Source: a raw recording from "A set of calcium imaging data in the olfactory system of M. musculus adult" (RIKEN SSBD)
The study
In vivo two-photon GCaMP imaging of the adult mouse olfactory system (sensory neurons, their axon terminals in glomeruli, and mitral/tufted cells), comparing activity during nasal airflow and during odors at several dilutions.

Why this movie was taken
It is one recording of many, not chosen for what it shows. A living, tracheotomized mouse expresses the calcium sensor GCaMP3 in mitral/tufted cells of the olfactory bulb (dendrites in glomeruli, inferred). Odor: anisol, 1:100 (inferred from the file name). Artificial sniffing, one cycle per 0.6 s (inferred). Stimulus times are not recorded; onset near 55 s is inferred from signal timing in sampled trials of this series, and the offset is unknown. Both panels show the same 509 x 509 µm field (1.99 µm per pixel). Left: gray fluorescence, lightly smoothed. Right: dF/F against the mean of 48-53 s, blurred; black no change, red +30%, yellow +80%, white +150% or more, blue -25%, cyan -50%. The 88 frames, 0.429 s apart (3-frame running mean), cover 39.9-77.3 s of an 81 s recording. There is no motion or bleaching correction, and the detector offset is not subtracted. Single sniffs cannot be resolved; fast flicker or banding may be aliasing.

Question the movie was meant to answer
Does mitral/tufted cell fluorescence change around the odor period, and if so where, in which direction and with what time course?

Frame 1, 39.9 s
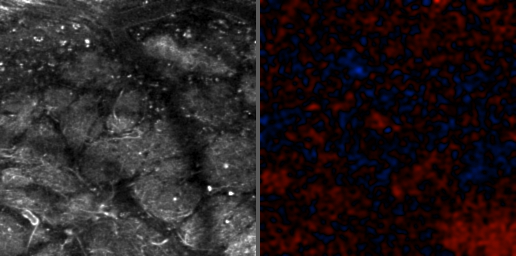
The mitral and tufted cells filmed here are the olfactory bulb's output neurons. Each typically sends one apical dendrite into a single glomerulus, where it branches into a tuft and receives glutamate from sensory axons that share one odorant receptor. The rounded, faintly textured patches, mostly about 55-120 µm across, are probably these glomeruli, filled with GCaMP3-labelled tufts. The darker gaps probably hold unlabelled periglomerular cells and blood vessels, and the brighter thin strands are probably dendrites.

In other work, spikes and synaptic input raise dendritic calcium and brighten GCaMP, while periglomerular and short-axon cells can inhibit the tufts. Nasal airflow without odor drives sensory axons in about half of all glomeruli (PMC13116878). With tracheotomy and artificial sniffing, nasal airflow is set independently of breathing, so the experiment can ask which glomeruli anisol excites or suppresses above any airflow-driven activity.

About 15 s before the inferred onset, the dendrites are near their resting state: most glomeruli differ from the later reference only by weak, patchy fluctuations. One bright glomerular region at the field's edge sits slightly higher, by about 10%, across a broad area. That could be ongoing or airflow-driven activity that later subsides, but slow drift or bleaching could also produce it, so a single frame cannot separate them.

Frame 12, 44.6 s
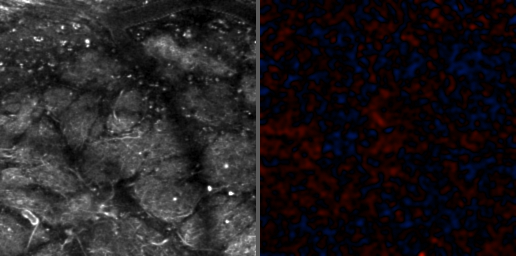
The mitral and tufted tufts stay near rest, with calcium in some of them wavering weakly, probably in step with the artificial sniffs. The glomerular region at the field's edge loses most of its small excess by 40.3 s, then swings back to about 7% near 41.2 s and 4% near 42.9 s before settling at reference. The bright elongated glomerular patch across the field wavers too, with gains of 4-10% near 40.3, 42.0 and 43.3 s. Successive swings are roughly 1.5 s apart, which is how a 0.6 s sniff cycle should appear when sampled every 0.43 s. Airflow therefore probably drives these tufts weakly even without odor, and the swings argue against bleaching as their cause, although a slow fall under them is not excluded.

Elsewhere, faint gains and losses come and go without persisting, and some glomeruli show little of this rhythm, as expected if airflow sensitivity differs between receptors. No sustained excitation or suppression is visible before the inferred odor onset.

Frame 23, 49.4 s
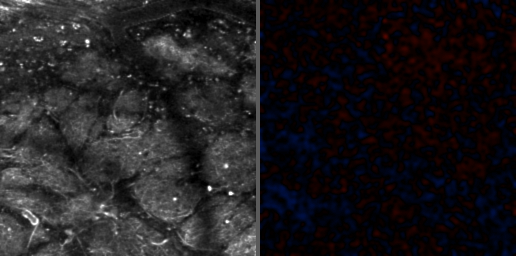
The mitral and tufted tufts remain near rest, with no sustained excitation or suppression before the inferred odor onset. Their weak fluctuations are sometimes glomerulus-sized: one rounded glomerulus dips slightly around 45.5 s, and its neighbour across the dark gap dips around 46.3 s, each returning toward reference within about a second or two. Because tufts in one glomerulus share receptor input and local inhibition, brief shared changes in airflow drive or inhibition could move their calcium together. These dips are too small and short to establish suppression.

A faint rise around 47.6-48.5 s spans several glomeruli and is gone by 49.4 s, when tufts on the opposite side are slightly dim. Such broad, shifting patterns could be sniff-linked calcium aliased by slow scanning, or slight tissue movement. The current moment falls inside the reference window, so its near-zero change is partly expected by construction; this interval mainly shows how much the baseline wanders.

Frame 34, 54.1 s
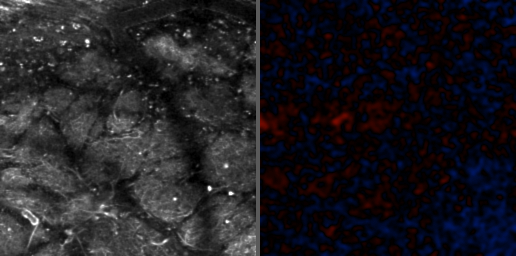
The mitral and tufted tufts still fluctuate around rest, but a tighter, patchier gain now appears in a few of them. At 54.1 s, calcium signal is raised, perhaps by 10-25%, in the ringed glomerulus, in a small part of the neighbouring glomerulus, and in tufts farther along the same row at the field's edge. Tufts in the opposite corner are slightly dim. The strongest spot is smaller than a glomerulus, so a few dendrites may be rising ahead of the rest.

This could be the first sign of odor-driven receptor input, since the onset near 55 s is only inferred and frame averaging blurs timing. One moment cannot show that, because comparable changes came and went just before. The large rounded glomerulus dipped at 50.2 s, rose as a unit at 52.4 s and was near reference by 53.2 s, when tufts across the field were weakly raised. Such glomerulus-wide swings probably reflect shared airflow drive or local inhibition, possibly aliased. Persistence will decide.

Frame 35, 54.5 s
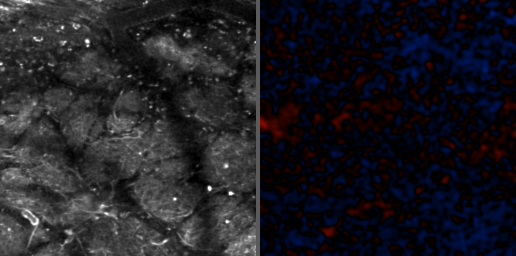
The row of tufts that rose at 54.1 s now diverges. Calcium stays raised in the tufts at the field's edge, where the gain spreads over slightly more of the patch, but it weakens in the ringed glomerulus and in the small spot of its neighbour. That argues against a shared rise gathering strength along the row. The edge tufts may be receiving stronger or longer-lasting receptor input, though each frame averages three scans and overlaps its predecessor, so persistence over one step is weak evidence.

Tufts in and around the bright elongated patch dip slightly, while part of the large glomerulus across the dark gap gains weakly. These opposite changes could reflect local inhibition or differently timed airflow drive, but they are no larger than earlier baseline swings. No odor response is established yet; the edge tufts are simply the best candidate for an early one.

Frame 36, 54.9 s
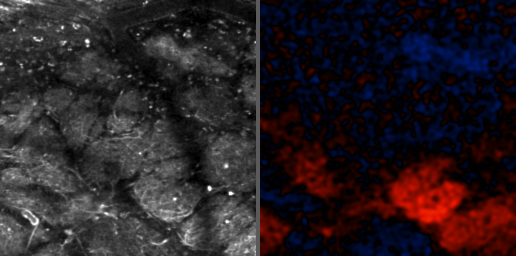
Several glomeruli now switch on together, and this looks like the start of the odor response. Calcium in the mitral/tufted tufts of the large rounded glomerulus jumps from reference to about 20% above within one step, up to 30% in places, filling the tuft out to its border. Its neighbour toward the field's corner and an oblique glomerular patch across the field rise less. This fits anisol binding receptors whose axons converge on these glomeruli, releasing glutamate onto every tuft inside. The bright punctum within the rounded glomerulus shows no gain, arguing against a general brightness shift.

The three-scan average probably dilutes a larger, newer rise. The risers all lie on one side of the field, beyond a boundary running straight across it, so they were probably just the tufts scanned after odor drive arrived. The quiet ones on the other side are not yet non-responders, and this order says nothing about which receptors are fastest.

The elongated patch dims by about 9%, perhaps through inhibition, but that is only slightly beyond its baseline swings. The edge tufts I favoured as early responders have instead weakened.

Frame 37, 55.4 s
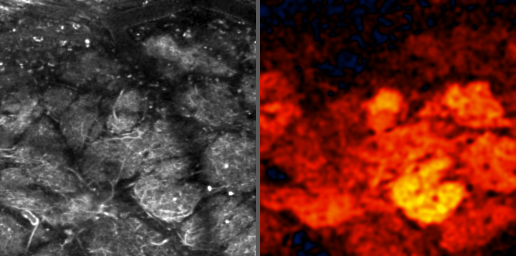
The odor response has recruited most glomeruli in the field. Mitral/tufted tufts in the large rounded glomerulus climb from about 20% to 60-70% above reference. The small glomerulus partly encircled by bright dendrites and one across the dark gap, both quiet a step ago, reach roughly 40-45%, and the punctate glomerulus beside the large one reaches about 35%. Anisol at this high concentration probably activates many receptor types, with strong input to these glomeruli. Bright puncta still show almost no gain and gaps between glomeruli stay dimmer, as expected for calcium rising in tufts rather than a global brightness change.

Recruitment is uneven: the corner neighbour gains only about 10 points beyond its first rise, and the tissue beyond the elongated patch stays near baseline. The late joiners support the earlier scan-timing caution, so their order is not reliable. Weak, diffuse gains may include out-of-focus dendrites or airflow drive.

The elongated patch now rises slightly, so its earlier dip should not be read as odor-evoked inhibition.

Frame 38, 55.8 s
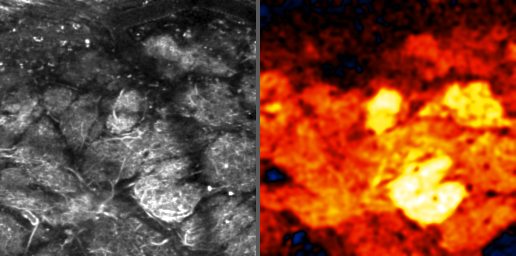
The odor response is still building, and excitation is now sorting the glomeruli by strength. Calcium in the mitral/tufted tufts of the large rounded glomerulus reaches roughly 120-150% above reference, the small encircled one about 100-120%, and the one across the dark gap about 80-100%. Most other tufts gain only about 30-60%. Receptors with high affinity for anisol probably drive the leading three, with weaker input elsewhere; slow GCaMP3 kinetics and frame averaging stretch the rise.

Within the small encircled glomerulus, both halves climb together but one stays ahead across a sharp border, perhaps reflecting two abutting glomeruli or different resting brightness. An adjoining lobe rises along with the large rounded glomerulus, so they may share receptor input. The punctum inside still lags.

The elongated patch now gains about 30-40% at one end, supporting weak excitation. Tissue beyond it stays near reference, and slight losses lie mostly in dim areas, so clear suppression is still not seen.

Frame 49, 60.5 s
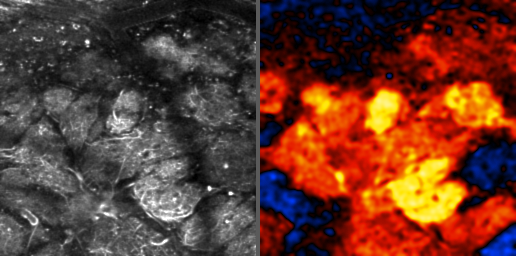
The odor response peaks and then splits into sustained excitation and clear suppression. Between 56.2 and 57.1 s, calcium in the mitral/tufted tufts of the large rounded and small encircled glomeruli reaches about 140-150% above reference. A small rounded glomerulus, only weakly active before, joins them at about 130%, showing that early amplitude did not predict peak strength. All then decline gradually but stay well elevated, perhaps through sensory adaptation or growing inhibition; odor offset is unknown.

The punctate glomerulus beside the large rounded one instead peaks at about 55-60% at 56.2 s, crosses reference near 58-59 s and settles 7-8% below it from 59.7 s. A patch at the opposite edge follows a similar course, ending about 10% below. A sliver of tissue in the field's corner shows no lasting excitation: it falls from 55.8 s and sits nearly 20% below reference by 58.8 s. Because the detector offset is included, the true losses are probably larger. Their sharp borders beside excited neighbours argue against bleaching or general defocus.

The cause is not visible. Local interneurons could inhibit these tufts, but in other work suppressed mitral/tufted calcium was nearly always matched by less glutamate input (PMC8059884), so odor may instead lower airflow-driven sensory drive. Proximity alone cannot explain it, since other neighbours remain excited.

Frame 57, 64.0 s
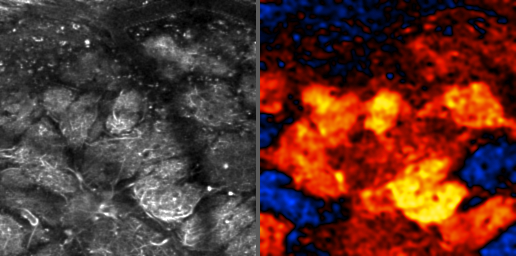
The odor response now depends on the glomerulus: some tufts lose excitation, others hold it and a few gain. Calcium in the broad, weakly excited tissue between the small encircled and large rounded glomeruli falls from roughly 30-45% to 20-25% above reference, patch by patch. The large rounded glomerulus slips only from about 85% to 75%. Its adjoining lobe falls further, from about 90% to 65%, which weakens my suggestion that the two share receptor input.

Meanwhile a glomerulus at the field's corner climbs from about 15% to nearly 30%, and the elongated tuft beside the small rounded glomerulus edges up by a few points. These opposite slopes argue against bleaching or simple odor washout as the sole cause. Weakly driven tufts may be losing ground to receptor adaptation or lateral inhibition, while the slow riser may have late-building input or be released from inhibition; calcium alone cannot separate these.

The suppressed punctate glomerulus and edge patch stay about 10% below reference and the corner sliver about 15-20%, so their inhibition, or loss of airflow drive, is sustained rather than a brief rebound.

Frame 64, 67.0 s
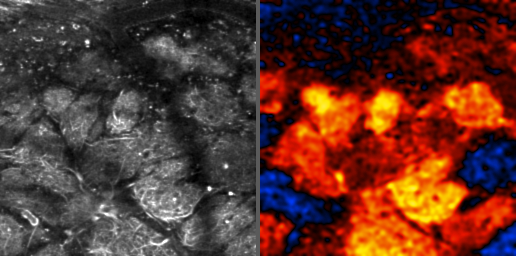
A glomerulus that had stayed weakly active through most of the odor response now switches on. Its mitral/tufted tufts, at the field's edge beside the large rounded glomerulus, hold near 15-20% above reference through 66.6 s, then jump to about 50% in one step, nearer 70% on the side scanned last, and their fine dendrites brighten together. The rise is sharply bounded, so a focus shift is unlikely. Because three scans are averaged, the true jump could be about three times larger.

The tuft lies at the end of the field where the odor response also appeared first, so it may simply be the first sampled after an event that other glomeruli share. A burst of its own, from recurrent excitation outrunning inhibition, is therefore only one possibility. An off-response to odor removal is equally possible: the excited glomeruli nearby slip by only a few points, but most were scanned earlier in the frame.

The strongly driven tufts otherwise hold near their levels, and suppression persists. The next scans must show whether this tuft is alone.

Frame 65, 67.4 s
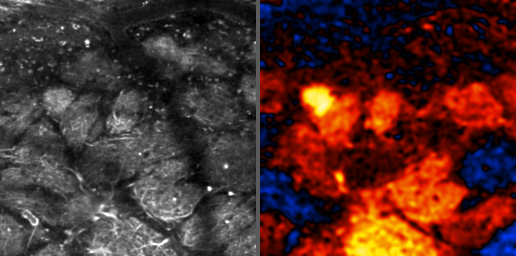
Most excited glomeruli now lose drive together, the first field-wide collapse in this response and a likely sign that odor has stopped reaching the receptors. Calcium in the mitral/tufted tufts of the large rounded and small encircled glomeruli drops from roughly 65% to about 40% above reference, and the glomerulus across the dark gap falls from about 47% to 28%. Such a drop within one averaged step fits input ending while calcium and GCaMP3 signal decay.

Three groups of tufts rise against this fall: the late-switching glomerulus reaches about 65-80%, the small rounded one about 100-120%, and a tuft at the field's edge beyond the dark gap climbs from about 9% to 25%. These opposite, sharply bounded changes argue against defocus. All could be off-responses, perhaps rebound as lateral inhibition lifts or a receptor-level response to odor removal.

The late-switching glomerulus rose one step before this collapse, but scan timing can account for that, so both probably belong to one event. The suppressed glomeruli have barely recovered, so their suppression outlasts this first fall, or offset is not yet complete.

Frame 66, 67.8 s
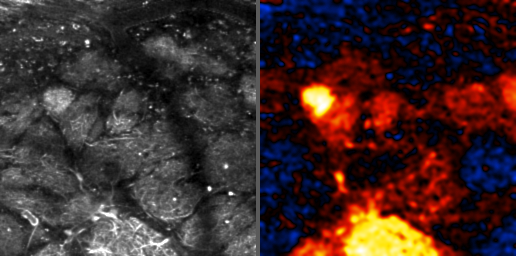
The collapse continues, strengthening the case that odor drive has ended around 67 s. Calcium in the mitral/tufted tufts of the large rounded glomerulus falls again, from about 43% to 14% above reference, leaving only scattered strands and spots higher. These may be dendrites that clear calcium more slowly. The small encircled glomerulus and the one across the dark gap also lose about 40% of their remaining signal, a speed compatible with calcium clearance and GCaMP3 decay.

Against this fall, the small rounded glomerulus reaches about 115-140%, the late-switching one fills more evenly to roughly 90-115%, and the tuft at the field's edge beyond the dark gap rises further to about 40%. Three separated risers favor off-excitation, perhaps rebound from lateral inhibition.

Weakly excited tufts on the opposite side now slip just below reference, possibly through inhibition or lost sensory drive. The suppressed glomeruli part ways: the punctate one stays about 8% down, so its suppression outlasts most of its neighbour's excitation, while the edge patch and the corner sliver recover about half of their loss.

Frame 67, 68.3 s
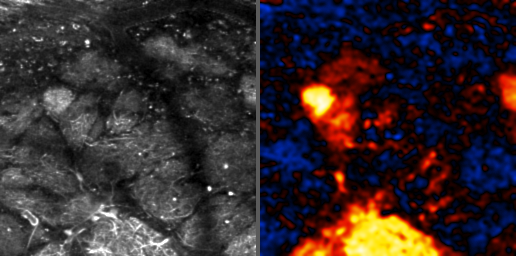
Odor-driven excitation has now largely drained from the glomeruli that led the response, while the off-excited ones remain active. Calcium in the mitral/tufted tufts of the large rounded glomerulus and of the one across the dark gap returns close to reference, and the small encircled one keeps only scattered spots. About a second of steady fall fits lost receptor input followed by calcium clearance and GCaMP3 decay.

A few strands in the large rounded glomerulus stay about 35% up while the tuft around them empties. Slow clearance, my earlier explanation, should have let them fade somewhat, so continued activity in a few dendrites, or a slight shift since the reference, must also be considered.

The small rounded and late-switching glomeruli ease only slightly, to about 105% and 90%, and the edge tuft beyond the gap strengthens to about 45%. Their peaks fall within about half a second of each other, so a shared trigger remains possible.

Suppression now ends in some tufts and not in others: the edge patch is back near reference and the corner sliver, nearly 20% down during the odor, crosses to about 4% above. The punctate glomerulus stays about 7% down, so its suppression does not depend simply on odor being present.

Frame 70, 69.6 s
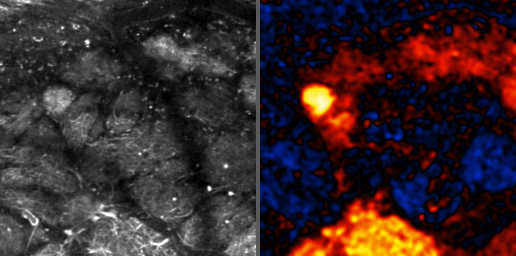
The bulb's activity after the odor keeps changing hands: a broad group of tufts now activates while the glomeruli that led the response sink toward or below rest. Mitral/tufted tufts in the elongated patch and the tissue beyond it, near or slightly below reference at 68.3 s, gain weakly at 68.7 s, reach roughly 15-30% by 69.1 s and hold there. The corner sliver suppressed during the odor also climbs, to about 15%. The sharp margin beside still-quiet tissue fits locally shared excitation, perhaps release from inhibition, though an airflow-locked swing cannot be excluded.

The large rounded glomerulus now dips slightly below reference along one flank, and the punctate glomerulus beside it stays about 8% down. The edge patch that had recovered slips back to about 6% down. Lasting inhibition or lost airflow drive could explain all three. The strands in the large glomerulus now fade too, from about 35% to 23%, which restores slow clearance as an explanation.

The late-switching glomerulus eases to roughly 60-75% and the edge tuft to about 33%, while the small rounded one holds near 100%, so the off-excitation is transient and fades at different rates.

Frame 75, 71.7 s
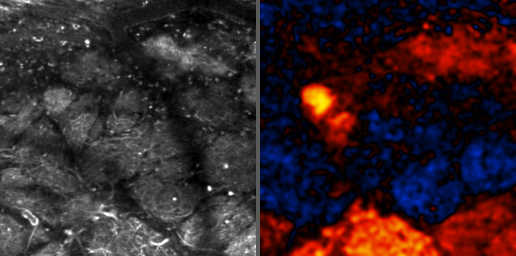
The glomerulus that responded among the strongest to anisol now goes fully below its resting level. In the large rounded glomerulus, calcium in the mitral/tufted tufts had dipped only along one flank. The loss spreads across nearly the whole glomerulus by 70.9 s and settles roughly 8-9% below reference, while the last raised strands shrink to a spot, further supporting slow clearance in those dendrites. Strong excitation followed by a sustained undershoot could reflect calcium-activated potassium currents, lingering local inhibition, or adapted sensory neurons that respond less to airflow.

The two halves of the small encircled glomerulus now part, one about 8% above reference and the other about 7% below, although they fell together after the collapse.

Its corner neighbour does the opposite of the large glomerulus, climbing from near reference at 69.6 s to about 15% by 71.3 s, and a glomerulus at the opposite corner gains about 10%. The sharp borders between rising and suppressed tufts make bleaching or a general focus shift unlikely; late rebound or local disinhibition is possible.

The earlier off-excited groups mostly ease: the small rounded glomerulus falls to about 60-70%, the late-switching one to about 40-45%, and the edge tuft nearly to rest, while the broad elongated group holds. The punctate glomerulus remains about 8% down.

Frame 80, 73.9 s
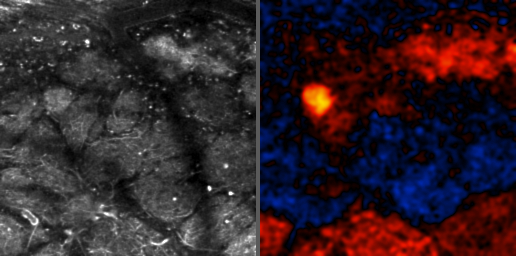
Most of the off-excitation is now subsiding, while inhibition or lost airflow drive holds other tufts below rest. Mitral/tufted calcium in the late-switching glomerulus falls smoothly from about 40-45% to 20% above reference over two seconds, slower than the collapse near 67 s. Its activity may therefore be tapering rather than stopping. The small rounded glomerulus eases only slightly, to about 55-60%, and its elongated neighbour fades from about 25% to 12%, but the broad elongated group holds, so clearance is not following one common clock.

The large rounded glomerulus stays roughly 8-10% down and its last raised spot disappears, as slow clearance predicts. The tissue between it and the small encircled glomerulus drifts weakly below reference. The punctate glomerulus stays suppressed by about 8%.

The two halves of the small encircled glomerulus stay apart: one gains slightly to about 12% while the other remains about 8% below reference across a sharp border. This strengthens the idea that they are abutting glomeruli with different inputs, not one with uneven resting brightness.

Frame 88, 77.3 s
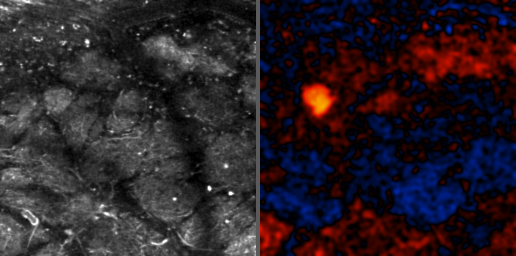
The off-excitation is now waning at different rates, while suppression outlasts much of it. Mitral/tufted calcium in the late-switching glomerulus falls to roughly 5-10% above reference. The large rounded glomerulus's corner neighbour fades unevenly and is near rest by 77.3 s. The broad elongated group weakens to about 10-15%, wavering as it did before odor, so airflow drive may modulate it. The small rounded glomerulus dips to about 40% near 76.4 s and ends near 50%, nine seconds after the large glomerulus emptied in little more than one. GCaMP3 decay alone cannot explain that, which suggests continuing input or firing.

Part of its elongated neighbour gains to about 20-30% around 75.6-76.0 s and loses it by 76.9 s, perhaps a short burst in a few dendrites. The two halves of the small encircled glomerulus remain distinct.

The large rounded glomerulus stays roughly 8-10% down, over six seconds into its undershoot, favouring lasting inhibition or reduced airflow drive. The punctate glomerulus also stays suppressed, by about 6-8%. Neither glomerulus has fully returned to rest when the movie ends.

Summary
Mitral and tufted cells carry the olfactory bulb's output. Their tufts in glomeruli receive sensory glutamate, and in other work local interneurons inhibit them. Before 54.5 s, the tufts fluctuated weakly around rest, some with a 1.5 s rhythm expected from sniffs sampled too slowly. At 54.9 s calcium rose in the large rounded glomerulus, and by 55.8 s most glomeruli were excited to different degrees. Excitation peaked at 56.2-57.1 s at about 140-150% above reference in the strongest, then declined unevenly. The punctate glomerulus rose to about 55-60%, then stayed about 7-9% below reference from 59.7 s; a sliver at the field's corner fell nearly 20% without lasting excitation. From 67.0 to 68.3 s most excited tufts collapsed, probably because odor input ended, while the late-switching, small rounded and another edge tuft rose. The corner recovered above reference and the elongated group joined at 69.1 s. The large rounded glomerulus then sank about 8-10% below rest and stayed there. At 77.3 s off-excitation persisted in a few tufts, so the network had not fully reset.

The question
Yes, fluorescence changes in both directions, and this movie answers that part clearly. Frames from 54.9 to 56.7 s show widespread, glomerulus-bounded excitation; 58.8-64.0 s show sustained excitation beside sustained suppression; 67.4-68.3 s show collapse with separate off-excitation; 70.9-77.3 s show lasting undershoot. Sharp borders, opposite changes in neighbours and image drift below 1 µm make bleaching, defocus or movement unlikely as the main cause. Two repeat trials of the same field show onset and collapse within about one frame of these times, the same off-excited glomeruli, and the same punctate suppression and large-glomerulus undershoot, so the pattern is locked to the trial rather than spontaneous. The corner suppression is less reliable: it is weaker in one repeat and absent in the other. Attribution to anisol remains an inference, because stimulus times are unrecorded and no air-only trial was available. Recruitment order cannot be read: at onset and collapse the first tufts to change were those scanned last, and in the repeats that boundary moved or vanished. Fractional changes are probably underestimates, since the detector offset is included. Whether suppression reflects inhibition or lost airflow drive remains unresolved.

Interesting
First, several glomeruli become most active as the others collapse, and their decays differ. This could be rebound from lateral inhibition or receptor-level off-responses. In awake mice, sniff bursts at odor offset can mimic such responses (PMC3610170), but artificial sniffing makes that unlikely here. I am confident of the pattern, which repeats, and unsure of the cause. Repeat with recorded valve times and varied odor durations, image sensory terminals, and block GABA receptors locally.

Second, tufts fall below rest by two routes: the punctate glomerulus is suppressed during the odor after a brief rise, while the large rounded one undershoots only after strong excitation. Both losses are near 10% and both repeat. Different mechanisms are possible, such as lateral inhibition versus potassium currents or adapted sensory neurons. In other work suppressed mitral/tufted calcium nearly always came with reduced glutamate input (PMC8059884), which favors lost sensory drive for the first. I am fairly confident of the two courses, less of separate causes. Stop nasal airflow to test for lost drive, and image glutamate with calcium.

Third, the small encircled glomerulus has two halves that respond together but separate after the odor, in the same direction in all three trials. They may be abutting glomeruli with different receptor inputs. My confidence is moderate; responses to an odor panel and receptor-tagged axons would test it.

